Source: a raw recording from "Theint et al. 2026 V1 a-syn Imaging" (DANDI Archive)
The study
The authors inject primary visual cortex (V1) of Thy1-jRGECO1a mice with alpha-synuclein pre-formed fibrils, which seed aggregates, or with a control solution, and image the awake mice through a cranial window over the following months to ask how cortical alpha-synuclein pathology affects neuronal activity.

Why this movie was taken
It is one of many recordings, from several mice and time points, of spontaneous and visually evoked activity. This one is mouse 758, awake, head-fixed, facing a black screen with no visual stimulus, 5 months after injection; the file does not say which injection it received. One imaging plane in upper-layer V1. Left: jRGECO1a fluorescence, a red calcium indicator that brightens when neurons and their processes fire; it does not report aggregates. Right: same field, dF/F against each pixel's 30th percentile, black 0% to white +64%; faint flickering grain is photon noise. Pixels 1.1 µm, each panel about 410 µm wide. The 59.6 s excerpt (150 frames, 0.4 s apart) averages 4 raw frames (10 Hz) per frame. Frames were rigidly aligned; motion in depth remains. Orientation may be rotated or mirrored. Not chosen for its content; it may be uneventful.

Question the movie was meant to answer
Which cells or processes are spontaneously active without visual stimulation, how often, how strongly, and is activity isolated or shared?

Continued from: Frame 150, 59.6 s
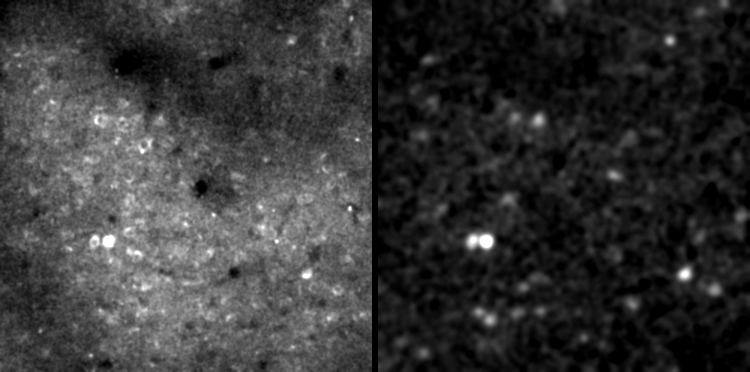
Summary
Spikes admit calcium into pyramidal neurons, jRGECO1a brightens, and the signal fades as calcium is cleared. In V1 of other Thy1-jRGECO1a mice it halves in 110–180 ms [PMC6181368], so one-frame flashes can be real and longer signals need repeated spikes. With only a black screen in view, these V1 neurons fire sparsely: eight or fewer somata are active in most frames, and the active set keeps changing. Sparse firing is broken by brief shared episodes. A core group, including the lower-field neuron and cells near the margin, bottom margin and mid-field, fires together at 6.8, 18.4, 27.2–27.6, 35.2, 42.0 and 47.2–48.4 s; other broad episodes come at 3.2, 25.6 and 50.0–50.8 s. Neuropil often rises with them and sinks in lulls (20.0–20.8, 38.0, 46.8, 51.6–52.0 s), probably reflecting shared or arousal-linked input. Puncta and tissue texture stay stable until about 48 s. The plane shifts in depth at 48.4–52 s and again from 56.0 s, so recruitment there is less certain. The movie ends with two adjacent neurons bursting together, one of them active since 0.0 s.

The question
Largely answered for this minute. Scattered somata are active, from none to about a dozen at once and about twenty at 50.4 s, with signals from modest to the display ceiling. Most events last one or two frames; a few bursts last 2–4 s. Two neurons each rise about fifteen times, while nearly half of the active spots are seen once. Weak or single-spike events may be lost in noise. Activity is both isolated and shared: before the plane shifts, co-activity exceeds what independent firing would give, and the strongest pairs lie 200–330 µm apart. Neuropil fluctuates widely across the field; whether streaks near active cells (50.0, 59.2 s) are dendrites is unresolved. One excerpt with unknown injection says nothing about alpha-synuclein's effect.

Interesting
1. A spread-out group of neurons fires together six times in 48 s, 5–12 s apart. Ensembles are known in spontaneous V1 activity [PMC8376248]. Common input, arousal or recurrent excitation could drive it; movement is unlikely because the tissue texture stays stable. I am fairly sure of the recurrence and unsure of the cause. Longer recordings with pupil and running measurements, then photostimulation of members, would test it; control mice and an aggregate label would show whether pathology matters.

2. Two neurons about 14 µm apart burst in overlapping sequence at 56–60 s and pause and restart together at 58.4–58.8 s. Shared input, coupling or chance could explain it, with some optical bleed-through. One of them had no visible body before the plane shifted, so their earlier relation is unknown. I am moderately sure both fire and unsure of any link. Neuropil-corrected correlations at a fixed depth, then paired recording, would test it.

3. One of that pair looks filled at rest and at 59.6 s, while its partner keeps a dark nucleus. A plane grazing the soma or indicator inside the nucleus could explain this, and display clipping hides detail when it is bright. Nuclear filling, a sign of poor health, was not seen in other Thy1-jRGECO1a mice [PMC6181368], so grazing is likelier. Confidence is low. A z-stack at rest and a nuclear stain would distinguish these.

